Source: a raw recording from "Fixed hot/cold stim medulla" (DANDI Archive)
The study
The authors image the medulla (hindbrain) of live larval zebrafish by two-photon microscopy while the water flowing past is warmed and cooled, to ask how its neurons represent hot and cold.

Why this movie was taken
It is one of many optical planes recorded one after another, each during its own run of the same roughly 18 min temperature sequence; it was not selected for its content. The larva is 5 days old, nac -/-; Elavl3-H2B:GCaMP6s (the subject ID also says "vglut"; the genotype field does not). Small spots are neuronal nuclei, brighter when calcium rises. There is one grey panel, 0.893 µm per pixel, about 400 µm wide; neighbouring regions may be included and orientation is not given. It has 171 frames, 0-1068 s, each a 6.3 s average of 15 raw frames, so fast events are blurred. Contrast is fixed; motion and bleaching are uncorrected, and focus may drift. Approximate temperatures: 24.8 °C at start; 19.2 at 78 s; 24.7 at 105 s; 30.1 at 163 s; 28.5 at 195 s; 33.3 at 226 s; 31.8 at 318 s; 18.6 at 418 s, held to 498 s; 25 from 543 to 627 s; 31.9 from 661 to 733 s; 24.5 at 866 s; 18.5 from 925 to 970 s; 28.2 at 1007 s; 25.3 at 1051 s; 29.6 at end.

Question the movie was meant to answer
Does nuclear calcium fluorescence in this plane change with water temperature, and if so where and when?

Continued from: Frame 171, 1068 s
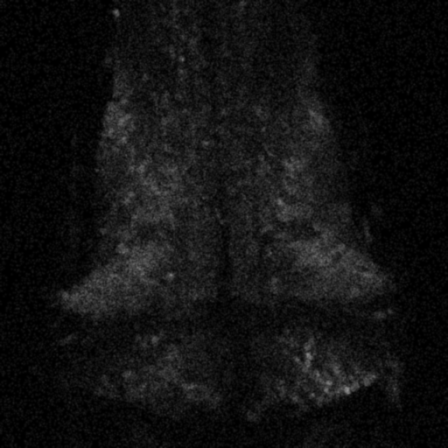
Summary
The hindbrain turns sensory input into motor commands. Here its neurons carried nuclear GCaMP6s, which brightens as firing raises calcium. Sustained heat near 32-33 °C brought two mass brightenings, at 220-232 s and 685-697 s. Both ran in the same order: cell groups beyond the gap began first, then the broad wide-end regions jumped, then the caudal columns. Strong arousal, seizure-like firing or spreading depolarization could produce this.

Each recovery took minutes and was not a simple decline. As the water cooled, signal rose again from about 327 s and 730 s. Cooling also raised the wide end and the groups beyond the gap at about 50-82 s and 898-936 s. Rewarming from cold brought a broad fall each time, steepening about 10 s in (88-113, 509-547 and 980-1005 s).

Tissue movement is a weaker rival than it looks. The tissue creeps about 13-23 µm within the plane, but after allowing for that, most resolvable nuclei match across both jumps, and the two plateaus show the same cells. The lateral pockets lose their outline because the nuclei ringing them dim, not because the neuropil brightens. A shift of a micrometre or two remains possible.

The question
Yes, fluorescence here changes with the temperature sequence, in repeatable places. Heat: single nuclei at the column edges on both sides lit near 30 °C (163-170 s) and again near 32 °C (660-666 s), the groups beyond the gap followed, then nearly the whole hindbrain. Cold: the wide end rose 20-39% and the groups beyond the gap about 10-19% in the first and last coolings, then faded, before or during rewarming. Warming from cold: all regions fell, the midline strips most strongly late on. The signal is not a simple readout of temperature: the second jump came about 30 s after the water reached 32 °C, the columns stayed bright at 371 s near 25 °C, and peaks of 28-30 °C gave no jump. Sensor brightness also varies with temperature, and the candidate cells are not specific, so hot or cold tuning is not established.

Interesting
1. Mass brightening sweeps the hindbrain in steps after sustained heat. Two other planes of this larva, recorded in separate runs, also jumped, at about 214-226 and 666-697 s in one and 315-327 and 691-697 s in the other; a third did not, and another larva showed smaller, graded heat rises. The event is therefore reproducible but variable in delay, as a threshold or build-up would be. I am fairly sure of the order here, unsure of the mechanism. Fast volumetric imaging with a calcium-insensitive nuclear marker, tail or motor-nerve recording, and graded heating would separate the explanations.

2. About 19 hindbrain nuclei brightened in both pre-jump warm periods, where about two would be expected by chance, yet the third warming, to less than 30 °C, hardly engaged them. They may be warmth-responsive neurons with a threshold near 30 °C. Confidence is moderate that they repeat and low on specificity; small temperature steps up and down around 30 °C would test it.

3. Straight-edged strips beside the midline were bright at the start, vanished in warmth and reappeared in both recoveries, about 190 s after the first jump at 18.6 °C and about 140 s after the second near 25 °C. They may be a neuronal class with high resting activity or slow calcium clearance that warming silences. Confidence is moderate that they repeat, low on the cause; transmitter-class reporters, and following the same nuclei with and without heating, would test this.

